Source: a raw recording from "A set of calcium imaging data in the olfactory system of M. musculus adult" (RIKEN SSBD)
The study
In vivo two-photon GCaMP imaging of the adult mouse olfactory system (sensory neuron cell bodies, their axon terminals in glomeruli, and mitral/tufted cells), comparing activity during nasal airflow and during odors at several dilutions.

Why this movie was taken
It is one trial of an odor series, not selected for what it shows, and may be uneventful. It films the olfactory bulb of a living, tracheotomized mouse with GCaMP3 (brighter when calcium rises) in mitral/tufted cells (dendrites in glomeruli, inferred). Odor: triethylamine 1:100 (dilution inferred from the file name). Artificial sniffing, one cycle per 0.6 s (inferred). Stimulus times were not recorded; odor onset is put at about 55 s by inference from the series, and offset is unknown. Both panels show the same 509 x 509 µm field. Left: fluorescence (gray). Right: dF/F against the 48-53 s mean: black no change, red to yellow to white increase, blue to cyan decrease. 88 frames, 0.429 s apart, 3-frame running mean, 39.9-77.3 s of an 81 s recording. No motion or bleaching correction; sniffs are not resolved, and fast flicker or banding may be aliasing.

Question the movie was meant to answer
Does fluorescence in this field change around the inferred odor time, and if so where, in which direction and for how long?

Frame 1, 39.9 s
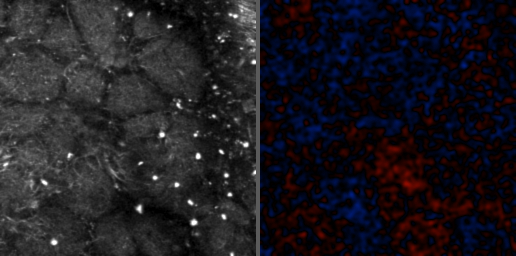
The mouse's olfactory bulb is idling between odors, its glomeruli driven, if at all, by the artificial sniff airflow. Each rounded domain of faint, even GCaMP3 fluorescence is probably one glomerulus, filled with the dendritic tufts of mitral and tufted cells; the dark seams would be unlabelled juxtaglomerular cells and glia. Thin fibers between the domains are probably dendrites. The scattered, very bright spots could be overfilled cells or autofluorescent debris, so their brightness alone does not mean activity.

From other work, sensory neurons expressing the same odorant receptor converge on a few glomeruli, where they release glutamate onto these tufts. Calcium then enters through glutamate receptors and voltage-gated channels, while local interneurons inhibit the tufts and can lower their resting calcium. Triethylamine, a volatile amine, should therefore excite a selective set of glomeruli and perhaps suppress others.

About 15 s before the inferred odor onset, most glomeruli sit near their later reference level, with only grainy fluctuations. One glomerulus-sized patch of neuropil, next to the fiber tangle, is modestly above it, and a neighbouring area is slightly below. The patch may reflect spontaneous or airflow-driven calcium, but slow drift or slight tissue movement could also produce it, and a single frame cannot decide.

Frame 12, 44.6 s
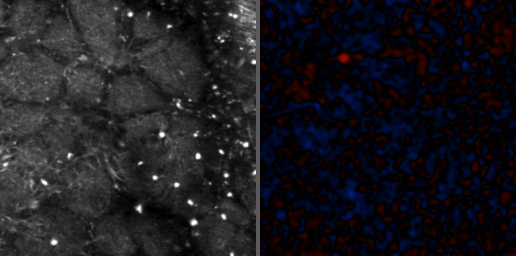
The bulb is still between odors, and its calcium wanders locally instead of rising as a whole. The neuropil patch noted earlier fades within about a second, returns weakly in the same place near 42.5-42.9 s, then is gone by 43.8 s. This argues against a steady drift. Intermittent bursting of one glomerulus's tufted and mitral cells, perhaps helped by airflow, is possible, but the swing is small and aliased sniffs or tissue movement could mimic it.

Two compact, roughly cell-sized spots also brighten: one among the fibers at about 41-42 s, fading afterward, and one at a junction between glomeruli, faint at 43.8 s and clear now. The second matches a small body that has brightened in the fluorescence image, probably a juxtaglomerular tufted cell firing spontaneously. Thin paired rises and falls along nearby glomerular borders suggest slight tissue movement, which could also bring a cell into focus.

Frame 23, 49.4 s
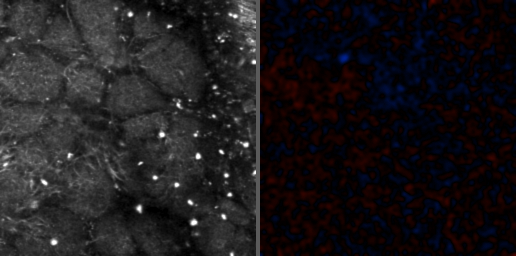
A single cell at the junction between glomeruli ends a calcium transient while the surrounding neuropil keeps wandering weakly, before any inferred odor. The spot is brightest near 45.5 s, weaker at 46.3 s and gone by 46.8 s, and its body dims in the fluorescence image too. A rise and fall over a few seconds without a matching shift of the neighbouring tissue favours a spontaneous burst in a juxtaglomerular, probably tufted, cell over movement into focus. Its slightly negative value now need not be inhibition: the reference spans 48-53 s, so the cell may simply brighten again later in that window.

Some neuropil changes follow glomerular outlines. The small glomerulus beside this cell dips at about 46.8-48.5 s, then rises slightly with its neighbour by 49.4 s; tissue beside the fibers rises briefly at 47.6 s. Glomeruli may fluctuate separately because each has its own receptor input and local inhibition, but swings this small could also be aliased sniffs.

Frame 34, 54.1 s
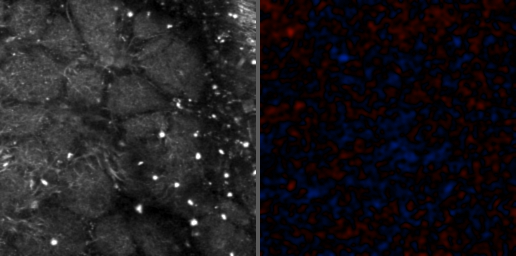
The same juxtaglomerular cell fires a second calcium transient, still before the inferred odor, so the bulb's baseline includes repeated activity in individual cells. It rises between 50.2 and 51.1 s, stays bright at 51.9 s, weakens by 52.4 s and is below reference again now, with its body brightening and dimming in the fluorescence image. This bears out the earlier suspicion that its negative values reflect a reference window containing a burst, not inhibition. Recurrence after about 6 s is much slower than the 2-3 Hz bursting of external tufted cells in mouse slices and nearer the 0.2-0.3 Hz bursts of mitral cells there [PMC5776129]. Each transient could still sum many fast bursts, so neither the cell type nor the source of the rhythm is known, and calcium cannot resolve the spikes.

A second compact spot, at another glomerular border, appears near 52.4 s, peaks around 53.2 s and fades; it could be another periglomerular cell or a dendrite. A thin streak in the small fibrous glomerulus at 53.2 s is too brief to separate from movement. The neuropil's weak, broad swings change sign within a second or two, and no glomerulus holds a rise.

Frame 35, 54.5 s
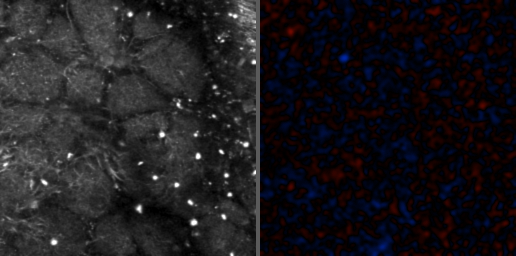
The bulb remains in its pre-odor state just before the inferred onset, with no glomerulus showing a coordinated rise or fall. The bursting juxtaglomerular cell stays below reference as a compact spot, now standing out more clearly from the tissue around it. This fits a return to its resting calcium after the second transient, judged against a reference that includes that burst. A true afterhyperpolarization or synaptic inhibition is possible, but this signal cannot separate them from that offset.

The weak dip across the central neuropil shrinks and breaks up within one frame, while tissue beside the fiber tangle stays slightly above reference. Neither exceeds the earlier baseline swings, so local synaptic activity, aliased sniffs and tissue movement all remain possible. Because each frame averages three, a very early odor response would also be blunted here; the quiet tissue gives a useful starting point for judging what follows.

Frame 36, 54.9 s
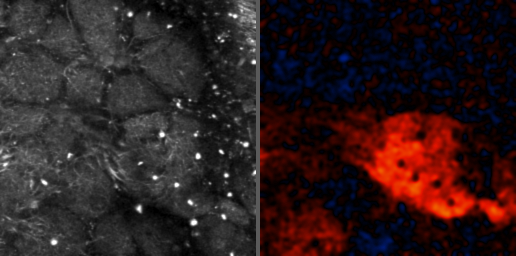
The bulb now responds, probably to triethylamine: a group of adjoining glomeruli beside the fiber tangle rises together within one frame, far beyond any baseline swing. A smaller neighbour toward the field's edge joins strongly, while another glomerulus and the tissue past the fibers rise more weakly. Receptor axons are probably releasing glutamate onto mitral and tufted dendrites, letting calcium in. The steep edges follow glomerular outlines, and dendritic texture emerges in the fluorescence image without the tissue shifting, so movement is unlikely. Three-frame averaging blurs the exact onset and dilutes the first rise.

The very bright bodies inside the active neuropil show as holes, so they barely change; this favours debris or unresponsive overfilled cells, though saturation could also hide a response.

The upper glomeruli do not join, which argues for selective receptor input rather than a general arousal or brightness change. Their faint dip is within baseline swings, so suppression is not yet shown.

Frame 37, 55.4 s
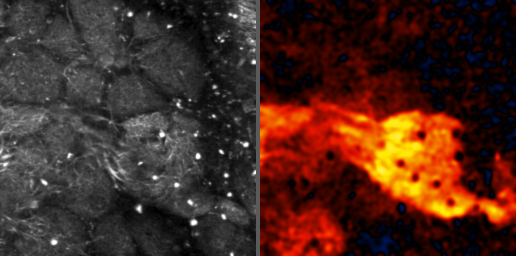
The odor response strengthens and spreads to more of the bulb's mitral and tufted dendrites. The first group of glomeruli climbs further, and the glomerulus past the fibers, barely raised a frame ago, now rises strongly. Its larger proportional jump suggests a later or slower start, perhaps from weaker or less sensitive receptor input, although three-frame averaging stretches both rises.

Elongated processes leading into the active group also light up, and fine dendrites sharpen in the fluorescence image without the tissue shifting. Calcium is therefore probably rising in dendritic shafts as well as tufts, as expected if spikes spread through these cells.

Selectivity persists: the glomerulus below the fibers rises only about 8%, while one beyond it rises about 23% and the first group over 50%. The faint dip in the upper glomeruli has given way to a slight rise, which weakens the case for suppression there; this could be weak input or out-of-focus light from active dendrites.

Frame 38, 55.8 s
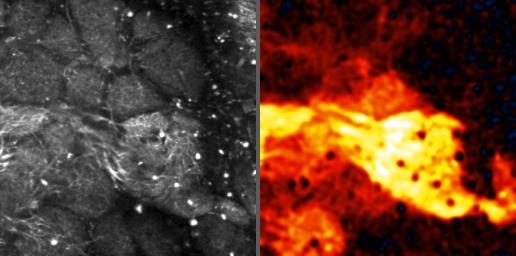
The odor response is still building, and weaker or later glomeruli are joining the strong ones. The first group climbs again, and the glomerulus past the fibers now approaches its level, so its lag was mostly one of timing. Processes between them rise in step, consistent with calcium spreading through dendritic shafts. Continued receptor input over successive sniffs probably drives the climb, though GCaMP3's slow kinetics and the three-frame averaging also smooth it.

The small glomerulus just above the active group now rises about 40% within its own rounded outline and brightens slightly in the fluorescence image. This favours real, weaker input there over light spilling from its neighbour. The next glomerulus over, and the one below the fibers, rise about 20%; scattered light or late recruitment by local excitatory circuits could contribute.

Selectivity narrows but holds: the large upper glomerulus toward the quiet edge barely changes, and no glomerulus shows suppression.

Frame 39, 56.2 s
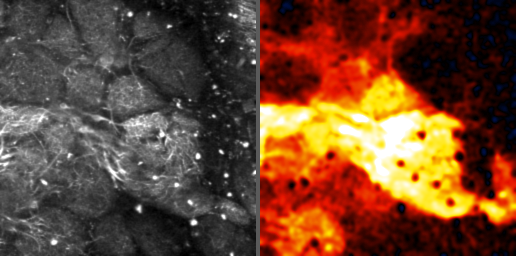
The odor response now grows fastest in a late-joining glomerulus, while the first responders slow down. The small glomerulus just above the active group jumps from a moderate to a strong rise within its own outline, and its tuft texture brightens in the fluorescence image. A thin process running away from it also lights up, probably a dendrite carrying calcium out of the tuft. Its lag of roughly half a second behind the first group could reflect weaker receptor input needing another sniff, or slow build-up through local excitation.

The next glomerulus over rises moderately, and a pair of rounded bodies at its border brightens strongly, probably juxtaglomerular cells recruited by the odor. They lie about 40 µm from the bursting juxtaglomerular cell, which shows no transient of its own and is now dimmer than the tissue around it. The first group gains less, and its small neighbour toward the field's edge is nearly flat, suggesting an approach to plateau, although the display scale is close to its limit.

Of the two large upper glomeruli, the one toward the quiet edge stays at reference, and the one bordering strongly active tissue rises only about 11%. This argues against scattered light as the main cause of the spread.

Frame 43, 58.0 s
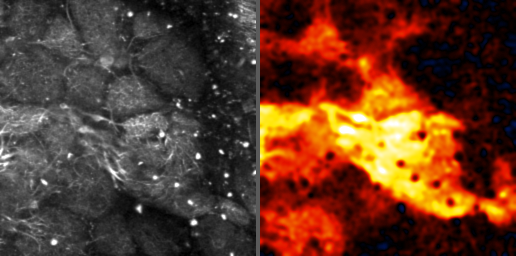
The odor response passes its peak and begins to decline at different rates across glomeruli, although strong activity persists. The first responders lose their most intense signal from about 56.7 s yet remain high. The late-joining small glomerulus peaks near 56.7 s and falls to a moderate level, its weaker neighbour drops from about 35% to 10%, and tissue below the fibers loses half its rise. Receptor adaptation, inhibition by local interneurons or odor ending could each reduce calcium entry; with offset unknown, this decline cannot separate them. The large processes fade least, perhaps because calcium clears more slowly in thick dendrites.

One upper glomerulus runs against the trend: it rises by 57.1 s and holds within its own outline as its dendrites sharpen, suggesting slower or weaker input.

The paired border bodies peak near 57.1 s and stand out as their neighbour fades, so odor input probably drives them directly or through their glomerulus. The separate bursting cell shows no clear transient, although about 6 s have passed since its last one. Odor-driven inhibition or a reset could have delayed it, but bright surrounding neuropil could hide a small burst. Faint negative patches in the large quiet glomerulus do not yet establish suppression.

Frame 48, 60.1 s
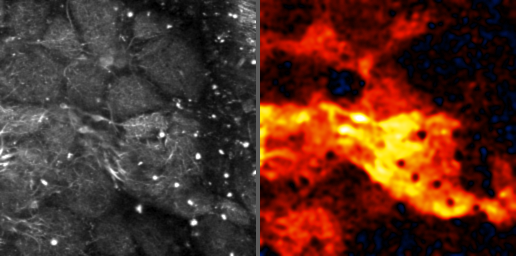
The bulb's odor response is decaying glomerulus by glomerulus, and one weakly excited glomerulus has already returned to about its reference. The late-joining small glomerulus loses most of its signal by 59.2 s, then levels off at a weak rise. The first responders fade slowly and remain strongly active, so shared dye kinetics alone cannot explain the difference; receptor input or local inhibition probably differs between them.

The weaker neighbour that peaked near 56.7 s falls fastest and turns slightly negative in its core from 59.2 s. Averaged over its outline it is within about 1% of reference, well inside its pre-odor swings, so its excitation has ended but suppression is not shown. Rapid loss of a weak response fits inhibition by periglomerular cells or fading receptor input. The large quiet glomerulus shows only patchy negatives.

Two compact, elongated structures among the thick processes stay brightest, perhaps tufted cell bodies or proximal dendrites that clear calcium slowly. The paired border bodies dim over about two seconds but stay well above reference, while the bursting juxtaglomerular cell still shows no clear transient.

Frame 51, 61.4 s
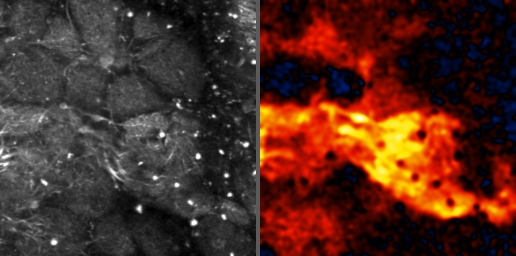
The bulb's odor response persists in the first responders while its weaker members decay. Mitral and tufted dendrites of the first group lose little signal over 1.3 s, but the late-joining small glomerulus, a small upper glomerulus and the one beyond the fibers all fade. Continued receptor input or slow calcium clearance could sustain the strong group.

Suppression remains unproven: the glomerulus that lost its brief excitation sits about 2% below reference, and the large glomerulus beside it, bordering the active tissue, turns negative in patches from 61.0 s. Interneurons driven by the active glomeruli may be reducing the spontaneous activity of these neighbours. Both dips lie within the pre-odor range, however, when the first of these glomeruli averaged nearly 3% below the same reference.

The paired border bodies hold a rise near 40%, as expected of juxtaglomerular cells under sustained odor drive. The separate bursting cell stays dimmer than its surroundings, so its spontaneous transients have been absent or hidden since the response began.

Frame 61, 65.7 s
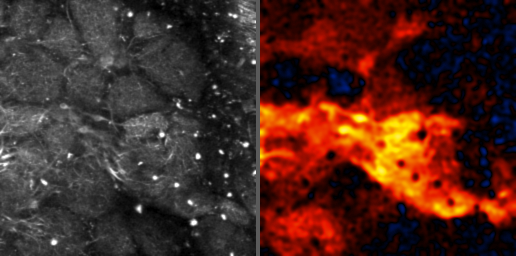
Triethylamine-responsive glomeruli hold a slowly declining calcium plateau, now about 11 s after the rise. The first responders and the two elongated structures among the thick processes decline slowly. GCaMP3 typically decays within a second or so, so slow indicator kinetics alone cannot explain this. Continued receptor input is likely, from odor still flowing or an amine lingering in the mucus, perhaps helped by recurrent excitation. Small ripples about every 1.5 s, shared by several of the strong glomeruli, are what 0.6 s sniffs would look like through this slow scan, and suggest the input is still sniff-driven. The small upper glomerulus and the late-joining one continue to fade.

The glomerulus that lost its brief excitation remains 2-4% below reference. It sat that low for most of the 8 s before the reference window too, so the offset may come from a slightly raised reference. Weak inhibition stays possible, partly masked by light from excited neighbours.

The bursting juxtaglomerular cell produces a transient near 62.3 s, its first clear one since the response began, then dims again. The paired border bodies stay steadily raised nearby, so the two respond differently to the odor. A process near them brightens at the end, but similar brief rises appeared earlier.

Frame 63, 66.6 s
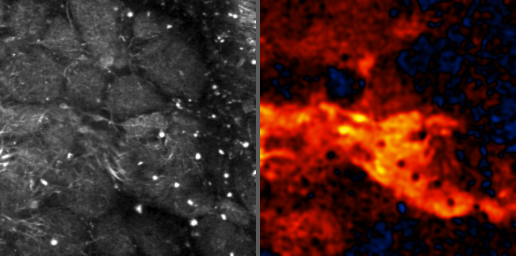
The first responders' plateau is starting to give way, with calcium in their tufts dropping more over this 0.9 s than the slow loss described earlier. The strongest patches of the main active glomeruli fade step by step at 66.1 and 66.6 s, and the glomerulus past the fibers and the moderate responder beyond the quiet one below them weaken too. A decline shared by separate glomeruli suggests that receptor input is falling, perhaps because the odor has ended or is clearing from the mucus, though adaptation or growing inhibition would look similar. An interval this short could also catch one slow swing.

The two elongated structures among the thick processes dim less. Cell bodies or thick dendrites probably clear calcium more slowly than fine tufts, or their cells are still firing.

The glomerulus that lost its brief excitation stays about 2% below reference, no lower than before the odor, while the paired border bodies stay well above it. The process near them dims again, so its brightening was brief. The glomerulus below the fibers dips at 66.1 s and recovers, which is no more than flicker.

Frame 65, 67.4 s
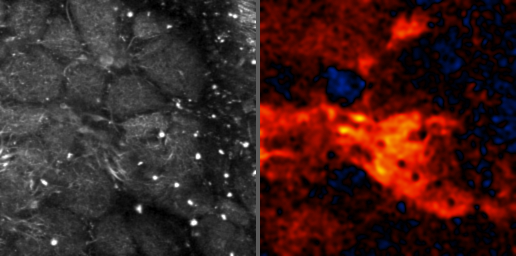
The odor response keeps decaying across separate glomeruli, but one small upper glomerulus rises against the trend. The first responders, the glomerulus past the fibers and the moderate responder all lose calcium, mostly between 67.0 and 67.4 s. The two elongated structures now dim too, so they lag the tufts rather than hold steady. This extends the shared decline and makes falling receptor input more likely, though adaptation or inhibition still fits.

The small upper glomerulus strengthens over both frames, from about 15% to 26%, with a tapering extension along its dendrites. It only regains its early odor level and does so before the others have finished falling, so a spontaneous burst, release from inhibition or its own odor dynamics could explain it; without a known offset they cannot be separated.

The glomerulus that lost its brief excitation now drops to about -6%, for the first time below its pre-odor range, and fills its outline almost completely. Its dip grows as its excited neighbours weaken, so inhibition does not simply track their activity; it may outlast it, or fading weak excitation may be unmasking it. Tissue below the fibers also dips in patches, but it has flickered before. The paired border bodies weaken, still above reference, and the bursting cell begins to brighten.

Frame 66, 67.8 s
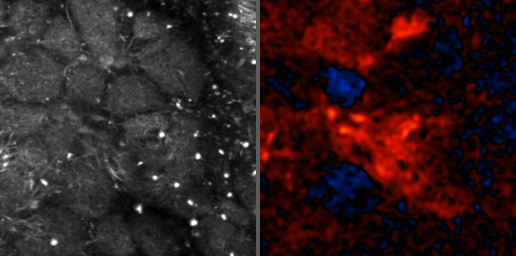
The triethylamine response now collapses: the first responders lose about half of their remaining calcium signal within one frame, and the glomerulus past the fibers falls toward reference. A drop this steep and shared, about 13 s after the rise, favours receptor input being cut off, probably by odor ending, over gradual adaptation. The small upper glomerulus holds its signal, so a general brightness or focus loss is unlikely.

Compact structures outlast the tufts. The two elongated ones dim but now stand out with a third body nearby, and a strip along the active group's edge persists, as expected if somata or thick dendrites clear calcium more slowly. The bursting juxtaglomerular cell brightens as the border bodies beside it fade, so it is starting another transient.

The glomerulus below the fibers turns negative across most of its area, so its dip at 67.4 s was probably the start of this change rather than flicker. Fading excitation, or less scattered light from active neighbours, may be unmasking inhibition, but it must persist to be convincing. The first undershooting glomerulus deepens to about -9%.

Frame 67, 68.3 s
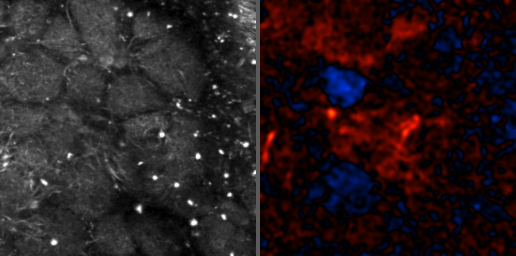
The triethylamine response is now nearly over in the tufts: the first responders lose most of what remained, and the glomerulus past the fibers is almost at reference. Two steep steps in under a second fit GCaMP3 decay after calcium entry stops, blurred by frame averaging, and strengthen the case for lost receptor input.

The compact structures part ways. The two elongated ones fade sharply, while the small body bordering the undershooting glomerulus and the strip at the active group's edge hold, the strip now resolving into a branched process, probably a dendrite. Slow clearance alone would not predict this split, so some cells may still be firing. The bursting juxtaglomerular cell is one: it peaks now, about 6 s after its last transient, with its rhythm apparently unaffected by the collapse around it.

The small upper glomerulus also drops, making its late rise a transient of about two seconds that ends with the general decline. The first undershooting glomerulus deepens to about -12%, far beyond its pre-odor swings, and the one below the fibers stays negative. Suppression of ongoing activity is now well supported in the first, less so in the second, although consecutive averaged frames overlap.

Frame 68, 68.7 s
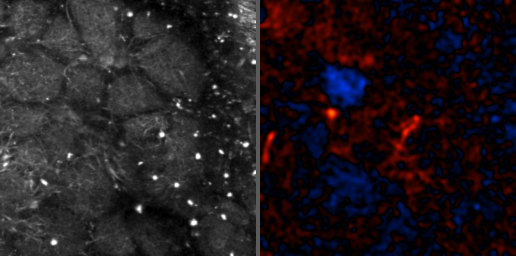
The tufts have almost finished clearing their odor-evoked calcium: the first responders shrink to scattered weak remnants, and the small upper glomerulus returns to reference, completing its transient.

Activity in a few compact elements now separates clearly from that decay. The small body bordering the undershooting glomerulus stays bright and even gains slightly, while the branched process dims only a little as the tuft signal around it disappears. A passively decaying soma should not gain, so the small body is probably still firing, perhaps a juxtaglomerular cell. The process could be a dendrite of another active neuron or a thick shaft clearing calcium slowly.

The first undershooting glomerulus holds its depth. The one below the fibers stays negative but patchier, and tissue past the fibers, excited earlier, now falls below reference. Dips after excitation could reflect lingering inhibition or reduced spontaneous firing, though this newest one is baseline-sized and slow drift could contribute.

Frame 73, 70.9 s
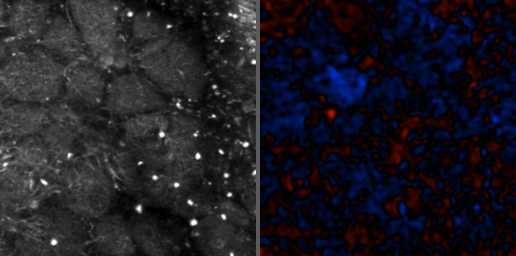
The bulb's odor-evoked excitation is now almost spent, as the last compact elements lose calcium after the tufts. A thin process at the field's edge clears first, by about 69.6 s. The branched process holds until 70.0 s, then fades to a fragment. The small body bordering the undershooting glomerulus dims gradually but remains above reference. Its continued firing, suggested last time, may be waning, though slow somatic calcium clearance would now fit as well.

The undershooting glomerulus stays well below reference, but its dip becomes shallower and less uniform from 70.4 s, perhaps as inhibition eases or spontaneous input returns. The glomerulus below the fibers also recovers into weak patches, so any suppression there was brief.

Meanwhile, faint dips spread over several upper glomeruli from 69.6 s. Widespread post-odor inhibition or reduced spontaneous firing could cause them, but their small size and poor match to glomerular outlines leave bleaching or focus drift equally possible.

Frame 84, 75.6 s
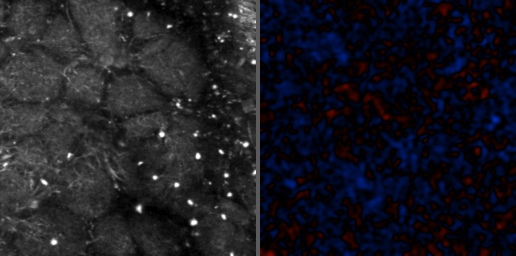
The bulb is returning to its pre-odor state, and the clearest suppression now lifts. The undershooting glomerulus climbs back gradually, shallower by 72.6 s, patchy by 73.4-73.9 s and near reference by 74.7 s, about 7 s after it first dropped clearly below its pre-odor range. Because it deepened as the excited glomeruli collapsed and then recovered in place, bleaching or a raised reference explains this dip poorly. Lasting interneuron inhibition that wears off, or spontaneous input that returns, fits better, though the mechanism remains a guess.

The small body beside this glomerulus fades slowly to a faint remnant, as its firing wanes or its soma clears calcium. The bursting juxtaglomerular cell fires again near 73.0-73.9 s, about 5 s after its last transient, with a rise smaller than its pre-odor ones. Its slow, roughly regular transients therefore outlast the odor response.

The faint upper dips break up instead of deepening, which weakens the case for widespread inhibition. Brief dips below and beside the fibers, and thin rises along glomerular borders, stay within baseline wandering or slight movement.

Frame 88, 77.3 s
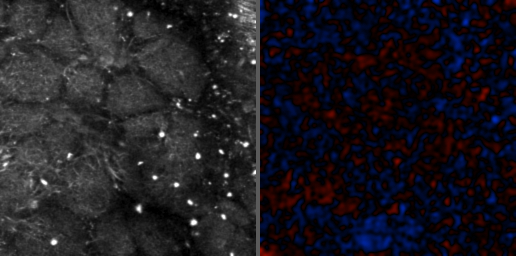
The bulb ends the trial close to its pre-odor state, with calcium wandering weakly and locally again. The dips beside and below the fibers fade by about 76.9 s, and the previously suppressed glomerulus shows no renewed fall. The bursting juxtaglomerular cell begins to brighten once more, about 4 s after its last transient.

A different glomerulus, farther from the fibers and beyond the one below them, falls gradually from 76.4 s, reaching a broad, shallow dip of about 6% now. This glomerulus barely took part in the odor response and also dipped before the odor, so its inhibition or spontaneous input may fluctuate. Coming about 9 s after the collapse, this dip need not be odor-linked. A very bright body nearby develops adjacent rise and fall edges, a sign of slight tissue shift, so a focus change could contribute.

Overall, triethylamine probably excited a selective group of glomeruli for about 13 s, with slower decay in a few compact elements. One neighbouring glomerulus, briefly excited at first, was clearly suppressed for roughly 6-7 s as the response ended, then recovered.

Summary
In the olfactory bulb, receptor axons excite mitral and tufted dendrites within glomeruli, while local interneurons restrain them. Here GCaMP3 reports calcium in those dendrites. Before the odor (39.9-54.5 s), the neuropil wandered weakly, and one juxtaglomerular cell burst near 45.5 s and 51-52 s. At 54.9 s adjoining glomeruli rose together. Others joined over the next 1-2 s, so by 56.7 s about two thirds of the field was raised, in graded fashion rather than all or none. Glomeruli peaked between 56.2 and 57.5 s, then declined at different rates. The first responders held a slowly falling plateau to about 66 s, faded and collapsed at 67.4-68.7 s, probably because receptor input ended. A few compact elements, perhaps somata or thick dendrites, decayed later. One glomerulus rose briefly, was back near its pre-odor level by 59-60 s, then fell clearly below it from 67.4 s as its neighbours collapsed, and recovered near 74.7 s. By 77.3 s only weak, local changes remained.

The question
The movie answers this clearly for increases and partly for decreases. Fluorescence rises at the inferred odor time, most strongly in adjoining glomeruli beside the fiber tangle, and stays high for about 13 s (54.9, 60.1 and 67.4 s). The large glomerulus toward the quiet edge barely changes. A decrease confined to one glomerulus reaches about -14% near 69 s and is clear from 67.4 to about 73.5 s (68.7 and 70.9 s); its slight negative values during the plateau are no lower than before the odor. A shallower dip of about 5% below the fibers, at 67.8-70.4 s, is less secure. Triethylamine is the likely cause, and a second trial of the same odor and field shows the same main responders and the same undershooting glomerulus, but onset is inferred, offset is unknown and there is no blank.

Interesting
1. One glomerulus is excited briefly, then suppressed most deeply after its neighbours' response collapses. In the second trial it is already about 8% below reference during the plateau, then deepens at the same stage. This could be lasting interneuron inhibition or lost spontaneous input. I am confident of the late dip, but not of the mechanism. Compare with blanks, image its receptor axons and locally block GABA receptors.

2. A small upper glomerulus strengthens around 67 s as the others fade, then returns to reference by 68.7 s. The second trial shows a similar late rise, beginning well before the collapse, so an odor-off response is less likely than slow odor dynamics or release from inhibition. Confidence in the rise is fairly high, in its cause low. Vary odor duration with recorded valve times and see whether the rise follows onset or offset.

3. A juxtaglomerular cell bursts near 45.5 and 51.5 s, shows no clear burst through the early odor response, then bursts again near 62.3, 68.3 and 73.4 s. In the second trial it also pauses during odor. Odor-evoked inhibition may interrupt a slow rhythm, though bright neuropil could hide small bursts. Paired bodies about 40 µm away behave differently, staying raised throughout the response. Confidence is fairly high for the bursts, moderate for the pause and low for cell type, since 5-6 s intervals are far slower than external tufted bursting in slices [PMC5776129]. Take long recordings with airflow on and off, then make a targeted patch recording and fill.

